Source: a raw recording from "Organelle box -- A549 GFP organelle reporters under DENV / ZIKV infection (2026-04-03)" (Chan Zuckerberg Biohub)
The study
Live A549 human lung adenocarcinoma cells, each well carrying one GFP-tagged organelle marker, were imaged in 3D every 6 h on a spinning-disk confocal under four conditions: two uninfected replicate wells, one well given Dengue virus and one given Zika virus. The collection allows organelle appearance to be compared across conditions over time; nobody chose this recording for what it shows, and it may be uneventful.

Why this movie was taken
It is one of 9 fields of the Zika virus well (D2) with this marker. Left: GFP-tagged NCLN, a marker for endoplasmic reticulum, as a maximum projection that may not span the whole cell depth (gamma 0.7; the brightest parts can saturate). Right: label-free phase, one plane, same field. There are 4 frames, at 0, 6, 12 and 18 h after the first; filming began a few hours after virus was added, dose not given. 0.352 µm per pixel. No channel reports which cells are infected. Cells can move, divide or detach unseen between frames. Bleaching, drift and focus are uncorrected. Fields of one well may overlap and are not independent replicates.

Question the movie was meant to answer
Do the NCLN signal, the shape of the cells or their number change over 18 h in a Zika-virus-exposed well, and if so how and in which cells?

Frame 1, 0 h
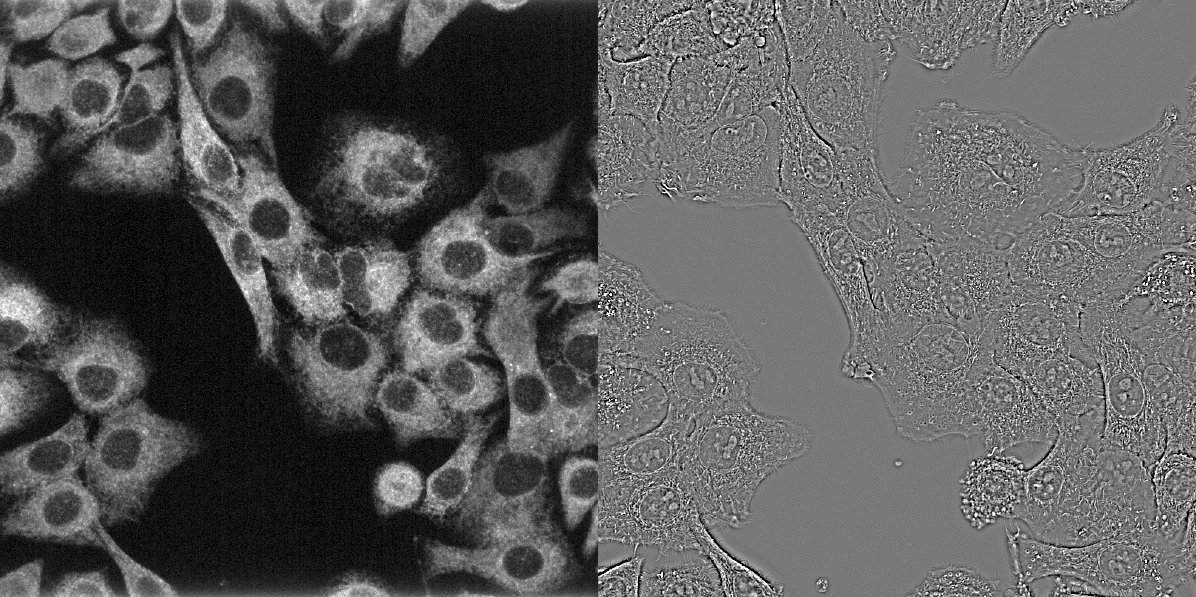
These A549 lung carcinoma cells carry GFP on NCLN (nicalin), an ER membrane protein. In other work, nicalin joins NOMO and TMEM147 in a complex that works with the Sec61 translocon as multi-pass membrane proteins are inserted. Zika virus depends on this organelle: its genome is translated at the ER into a membrane-spanning polyprotein, and its RNA is copied in pockets of remodelled ER membrane, often gathered near the nucleus. The experiment asks whether exposure reorganises NCLN-bearing ER or changes cell shape and number.

Most cells now have ordinary ER architecture. NCLN forms a fine network, denser around the nucleus and thinning toward the flat edges, and rims many nuclei because the nuclear envelope is continuous with the ER; nuclear interiors are dark. Brightness varies between cells, probably through differences in expression and thickness. The cells form spread or spindle-shaped groups with open substrate between them, so they have room to migrate and divide. One very broad cell has a lobed or multiple nucleus, and a compact, bright cell with a blebbed surface may be dying, dividing or poorly attached. Neither identifies infection. Virus has already been present for a few hours, so this is not a pre-infection baseline.

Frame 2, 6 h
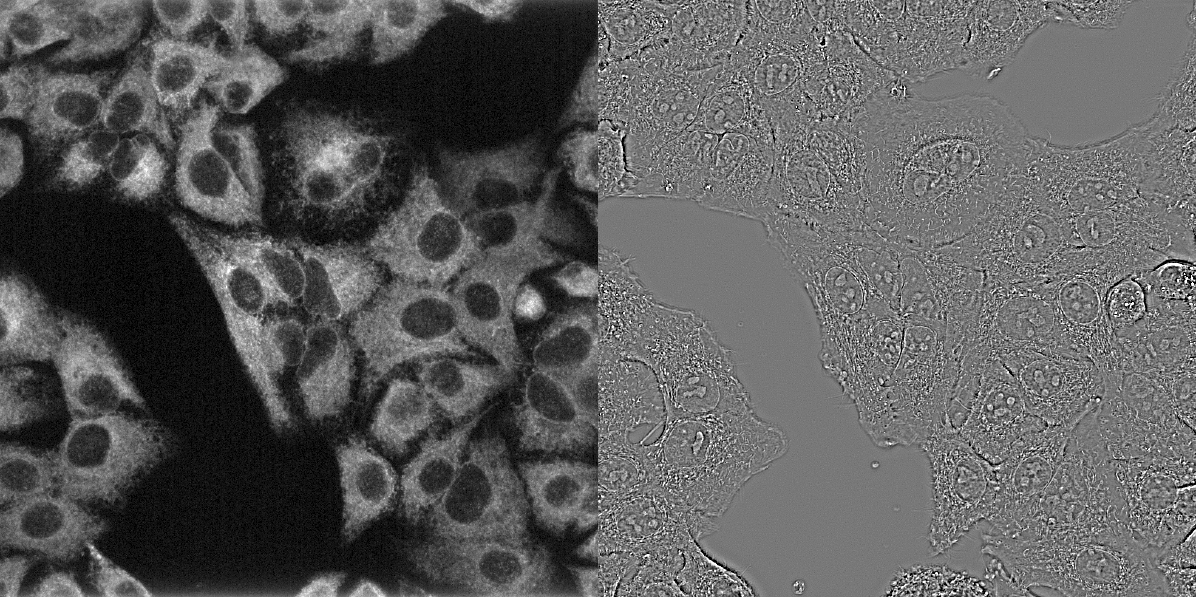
The cells are migrating, re-spreading and probably dividing, while most keep an ordinary ER. They close part of the open substrate, which falls from about 23% to 19% of the field. In the centre, the large cell with one round nucleus at 0 h is replaced by two cells with smaller nuclei facing each other across a shared border, probably its daughters. Six hours is still too long to match every cell. NCLN remains a fine network around dark nuclei in most cells, with no shared shift toward juxtanuclear clumps, although a pair of cells at upper left carry bright ER on the sides away from their apposed nuclei.

The very broad cell stands out: its NCLN is now concentrated in a patch beside two separate nuclear profiles, above a sparse, coarse peripheral network, which favours multinucleation over a single lobed nucleus. In other work, Zika made the ER network sparser and gathered ER beside the nucleus in HeLa cells [PMC10754076]. Here the patch is still diffuse, and uninfected cells of this line can also hold a diffuse bright ER patch beside the nucleus, so it does not identify infection.

The compact blebbed cell has probably re-spread: a flat cell with a normal dark nucleus now occupies its place beside the same neighbour, which argues against its having been dying. Another small, round, bright cell has appeared in the right-hand group, possibly rounded for division, poorly attached or damaged. Widespread cell loss is not evident.

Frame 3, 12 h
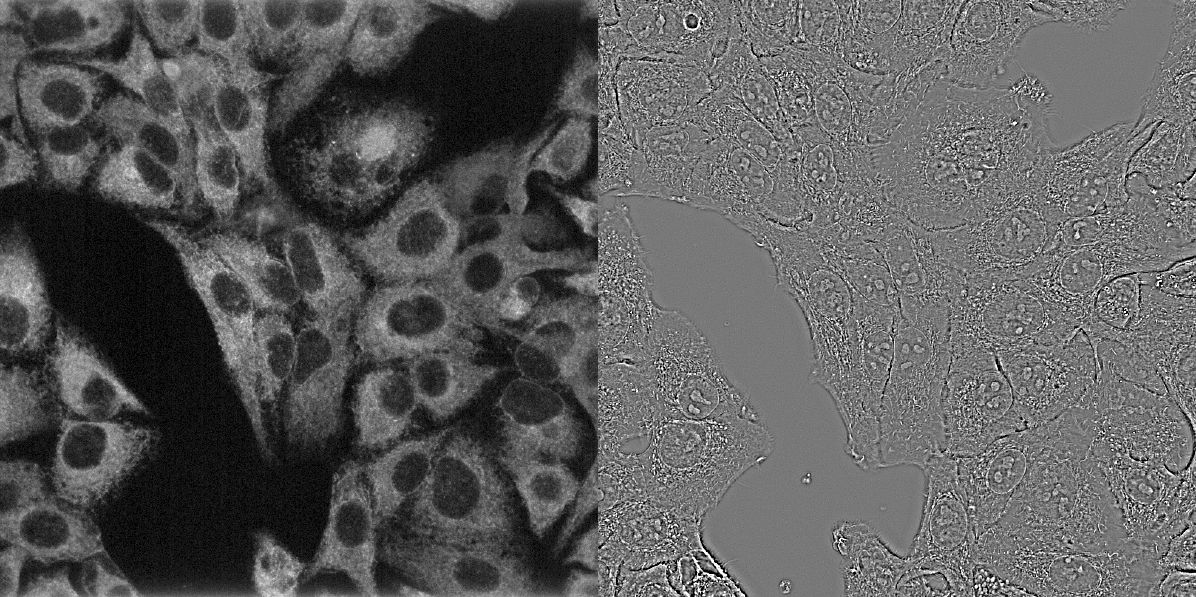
The broad cell keeps reorganising its ER, while its neighbours mostly migrate and reshape. Its NCLN patch has become a compact, smooth-edged mass about 13 µm across, close to the size of a nucleus; it is rounder and more sharply bounded than before rather than brighter. A few bright puncta lie nearby, the surrounding network is coarse, and the nuclear rims are less distinct. An overlapping cell is unlikely, because phase shows no separate cell outline over the mass. Zika-driven membrane remodelling is a good candidate: in HeLa cells, Zika gathers ER into large perinuclear compartments that form quickly from about 16 h after infection [PMC10754076]. Two other Zika-exposed fields of this well also contain cells with a compact juxtanuclear NCLN mass at 12 or 18 h, some with peripheral puncta, whereas the three uninfected fields compared show only diffuse juxtanuclear ER. Stress or early degeneration remains possible, and no marker shows that this cell is infected.

Nearly all other cells retain a fine network and dark, well-defined nuclei, so NCLN-bearing ER shows no field-wide reorganisation. The groups keep spreading, and open substrate falls to about 14% of the field. A granular, blebbed cell now reaches into the lower gap, probably one that lay at the field edge earlier. The small round cell on the right, if it is the same one, now shows a clear round nucleus with an intact NCLN rim beside a bright cap of ER. This favours slow re-spreading over death.

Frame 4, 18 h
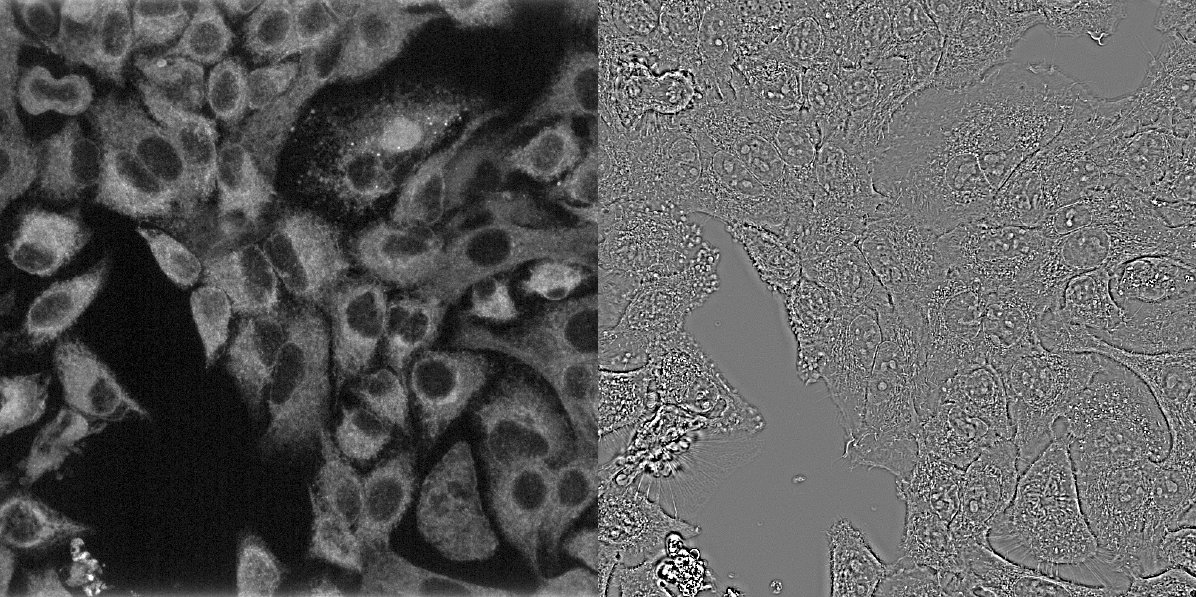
Damage and division now occur side by side. On the lower-left margin, a cell that was well spread at 12 h has shrunk to a ragged body with distorted ER and no clear nucleus; phase shows a refractile, blebbed mass with a fan of fine fibres left on the substrate where its edge retracted. Bright clumps below look like a second, fragmenting cell, while several neighbours stay attached with intact nuclei. This could be early Zika cytopathic effect: in one study, infected A549 cultures began to round and lose adhesion about 24 h after infection [PMC9431523], close to this stage. Uninfected cells also die sporadically, and infection is unmarked.

Elsewhere, a dumbbell-shaped cell at upper left is probably in late mitosis or cytokinesis. Two small teardrop cells replace the long spindle cell bordering the gap, probably as its daughters. A large triangular cell at lower right has probably entered mitosis: NCLN fills it without a nuclear rim or normal nuclear void, phase shows a cluster of thread-like structures where a nucleus should be, probably condensed chromosomes, and retraction fibres fan from its shrinking edge. An uninfected field also contains an angular cell with a mitosis-like NCLN pattern, so failure to round up does not exclude it. Zika exposure has therefore not stopped division across the field, and open substrate has shrunk to about 10%.

The broad cell keeps its rounded NCLN mass, with more scattered puncta and sparse peripheral ER, yet stays spread, which weakens rapid degeneration. Most other cells retain ordinary ER, so the clear changes remain local.

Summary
A549 cells keep NCLN in an ER network continuous with the nuclear envelope. This is the organelle where, in other work, Zika translates its polyprotein and copies its RNA. At 0 h most cells had a fine network around dark nuclei, and open substrate left them room to move. By 6 h cells had migrated and re-spread, a blebbed cell had probably flattened again, and a large central cell had probably divided. One very broad cell, probably multinucleate, had gathered NCLN beside its nuclei above a sparse periphery. By 12 h that patch was a compact, smooth mass about 13 µm across with puncta nearby. At 18 h the mass persisted with more puncta, yet the cell stayed spread. Also at 18 h, one lower-left cell had contracted with distorted ER and retraction fibres, and a second near it was fragmenting. Division continued: a dumbbell-shaped cell was probably in late mitosis or cytokinesis, a triangular cell had probably entered mitosis, and two small cells at the gap edge were probably daughters. Most cells retained ordinary ER, so migration and growth coexisted with local damage.

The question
Partly answered. The NCLN network shows no field-wide reorganisation at 0–18 h. Mean NCLN signal over cells falls about 20%, but falls of about 10–20% in three uninfected fields mean that bleaching or spreading could explain it. The clear ER change is in the broad cell (6–18 h), with distorted ER in a contracting lower-left cell (18 h). Many cells change shape by migrating and crowding, and open substrate falls from about 23% to 10% of the field; uninfected fields fill in too. Cell number shows no large loss and probably rises, roughly from 45 to 65 by eye including cells cut by the edges, though movement across the edges makes this imprecise. Compact NCLN masses like the broad cell's occur in both other Zika fields compared and in none of three uninfected fields. This makes a link to Zika exposure more likely but cannot prove it: infection is unmarked, no pre-infection frame exists, and all the Zika fields come from one well.

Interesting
1. The broad cell condenses NCLN into a rounded mass. This could be a viral replication compartment, like the perinuclear ER compartments seen in Zika-infected HeLa cells [PMC10754076], or stress-induced ER aggregation; an overlapping cell is unlikely because phase shows none. Diffuse juxtanuclear ER also occurs in uninfected cells, so the smooth, compact form is what sets it apart. Condensation is likely real and a viral cause plausible but unproven. Staining for Zika envelope protein and double-stranded RNA, inspecting the 3D stack and correlative electron microscopy would test it, alongside large multinucleate cells in uninfected wells.

2. Two nearby cells at the lower left contract or fragment between 12 and 18 h. Clustering could reflect local viral spread, signals from a dying neighbour or chance. Damage is fairly certain, viral cause is not, although the timing fits the start of rounding in infected A549 cultures [PMC9431523]. Imaging every 10–15 min with a caspase reporter and a Zika infection reporter, across all fields and uninfected wells, would show whether infection precedes death.

3. The triangular cell at 18 h lacks a clear nuclear void and rim, with thread-like structures in phase and retraction fibres at its edge. Early mitosis is the best reading, with moderate confidence, although it has not rounded; nuclear damage or overlying ER are alternatives. A DNA dye, a lamin marker and frames every few minutes would decide.

